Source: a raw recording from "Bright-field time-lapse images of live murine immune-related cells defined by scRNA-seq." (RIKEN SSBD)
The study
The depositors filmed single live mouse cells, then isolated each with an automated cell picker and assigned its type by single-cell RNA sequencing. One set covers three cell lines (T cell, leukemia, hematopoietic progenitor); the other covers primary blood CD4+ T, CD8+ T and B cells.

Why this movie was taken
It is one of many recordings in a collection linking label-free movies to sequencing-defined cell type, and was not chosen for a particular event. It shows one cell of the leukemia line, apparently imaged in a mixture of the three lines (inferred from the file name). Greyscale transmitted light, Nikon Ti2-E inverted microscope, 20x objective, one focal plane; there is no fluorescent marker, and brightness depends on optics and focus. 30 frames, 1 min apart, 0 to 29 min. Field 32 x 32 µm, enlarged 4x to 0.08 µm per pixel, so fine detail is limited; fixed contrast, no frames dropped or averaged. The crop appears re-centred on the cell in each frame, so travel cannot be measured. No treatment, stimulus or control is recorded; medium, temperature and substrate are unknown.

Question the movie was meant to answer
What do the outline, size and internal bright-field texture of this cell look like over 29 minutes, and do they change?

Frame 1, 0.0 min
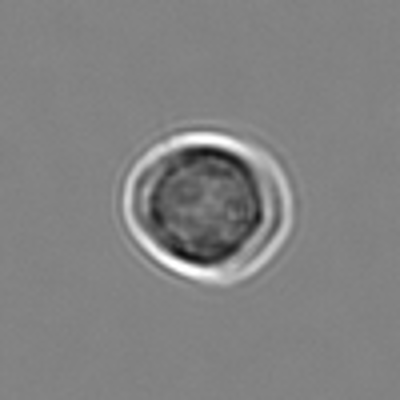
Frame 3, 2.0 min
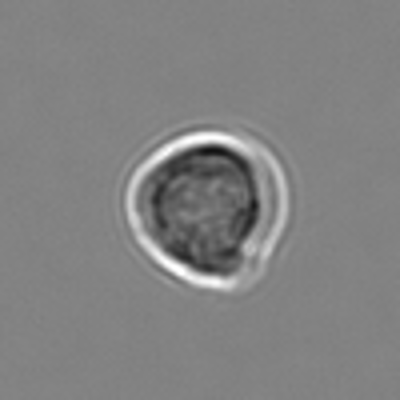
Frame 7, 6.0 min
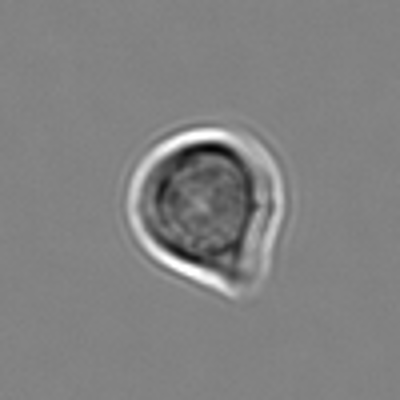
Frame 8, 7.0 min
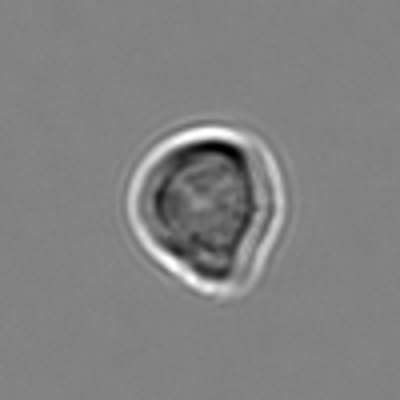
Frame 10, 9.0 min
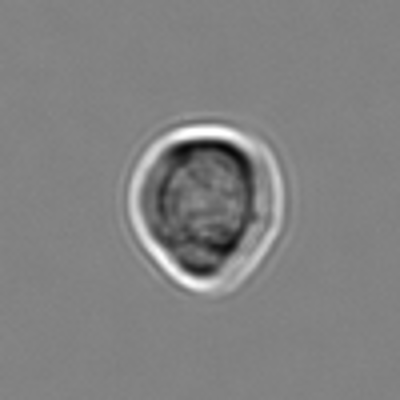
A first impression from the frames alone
Both clear bands stay fixed to one image axis: stable polarity or direction-dependent optics. Seen: the broader crescent stays on the same flank in all frames, with a narrower band opposite, while the flanks between keep a heavier dark rim and closer bright edge despite repeated reshaping. Inference: this could be a lasting hyaline cap or a weakly attached lamella. The same fixed two-sided pattern could also come from tilted illumination or astigmatism, an alternative my notes did not consider. The crescent's far end turned slightly with the contents at 7-9 min, which favours real structure but weakly. Established: some polarised white blood cells and tumour cells hold persistent organelle-poor caps.

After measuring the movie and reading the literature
Double rim on two cell sides, cause undecided
One mouse leukemia cell, of six cells checked, shows a doubled outline on its left and right sides for half an hour; direction-dependent illumination of an out-of-focus cell and a real clear zone at the cell edge both reproduce the look in simulation, so one movie cannot say which it is.

What remains undone comes first: no sample rotation, beads, z-stack or uncropped field is available, and the simulations I could run do not decide between the two main explanations.

The cell is a small rounded leukemia cell that reshapes and extends and withdraws pointed corners, keeping a clear band on its right and a narrower one on its left. This is real in the pixels of 1 of 6 movies. Both flank gaps exceed both pole gaps by more than 0.4 µm in 23 of 30 frames, against 0-3 of 30 in five other cells, two of them from the same plate; the right gap is the wider one in 30 of 30. The band axis varies by about 5°.

The first reader asked whether the fixed axis means polarity or optics. It shows neither. From frame 8 the interior has no net turn, and the method recovers imposed turns, so cell axis and camera axis are not separated. The reported turning at 7-9 min is not above chance.

For optics: a round simulated ball lit from two sides and defocused gives the split flank rims and single pole rims; the changing interior is weaker along the band axis than in five controls; and in the last frame the Fourier notch moves while three of four gaps fall below earlier values, one only just.

Against optics: same-plate cells are clean, so a plate-wide fault is excluded and a local light path or off-focus cell must be assumed. Simple astigmatism does not split the rim. The interior is not suppressed as plain image doubling requires. Left and right are unequal. Rim-brightness anisotropy on a similar axis appears in two other movies but points elsewhere in three. A simulated physical cap under ordinary round optics matches as well.

Could image processing make it? The movie was cropped, re-centred and enlarged by bicubic interpolation, with no averaging recorded. The same steps were applied to the five movies without bands, so these alone are an unlikely cause; an unrecorded blend of frames is disfavoured by the interior spectrum.

I put direction-dependent illumination with defocus at about 45%, a real crescent or lamella at 35%, a mixture at 15% and simple astigmatism or ghosting at 5%. Position-dependent transmitted-light contrast in plate wells is known, as is lasting one-sided polarity in other cells. No publication of the dataset was found. The bands should not be read as polarity without a membrane-labelled z-stack. 'Artefact' is the leading label, not a demonstrated one.

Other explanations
(1) Real clear crescent (organelle-poor cap or thin lamella) with a clear edge opposite, about 35%. For: 1 of 6 cells only; wider right band in 30 of 30 frames; the right rim is clearly split and the left only weakly; a simulated cap under round optics gives the same picture. From frame 8 the interior has no net turn (-12° to +3° in total by two radii; imposed 30° turns recovered as 24-33°), so a fixed image axis is what a non-turning cell would show. Against: interior anisotropy; joint change in frame 30. A direction-dependent blur could itself bias the turn measurement towards zero. (2) Mixture of a real right-hand crescent and anisotropic optics, about 15%: fits the left-right inequality; not separable in one focal plane. (3) Simple astigmatism, ghost or double exposure, about 5%: simulated astigmatism lacks the split rim, and the interior spectrum does not match a ghost. (4) Noise, repeated frames or segmentation error: rejected; minimum frame difference 2.63 grey levels and the bands are visible by eye.

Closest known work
Nearest opened for the optical reading: PMC10082838 (passages read): curved medium in microplate wells deflects transmitted light, so contrast depends on position. Same: position-dependent optics in live-cell plates. Different: phase contrast, and no two-sided double rims in the passages read. Nearest opened for the polarity reading: PMC4328143 (passages read): zebrafish progenitors with an invariant polarised shape and one large front bulge. Same: lasting polarity. Different: pear-shaped, one-sided, another organism. Not opened, abstracts only: PMC11972447 (meniscus effect); PMC4522647 (leader blebs in confined cancer cells). Left as new: at most a two-sided clear band in one unlabelled leukemia cell, if it is real.

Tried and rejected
Cepstrum for a ghost peak: uninformative. Wiener deconvolution: left ringing; not used. Notch shape, straight or curved: shifts from about 12 to 14, then lost; undecided. Interior-only static spectra: main -0.31 ± 0.08, but other4 -0.19 ± 0.09, and other5 is as anisotropic at another angle, so weak. Interior rotation as a discriminator: too little turning; at the smaller radius one late step read -39° at correlation 0.66, below the null maximum of 0.74. Row-wise gaps: mostly 2.2-2.8 µm along the flank, with wrong-edge failures. Outline tip angle: too noisy. First forward model: astigmatism alone widened the gap in x (2.08 against 1.28 µm in one case) without splitting the rim; its gap finder failed where contrast was inverted. Simulated indices, apertures and defocus were chosen by hand, not fitted.

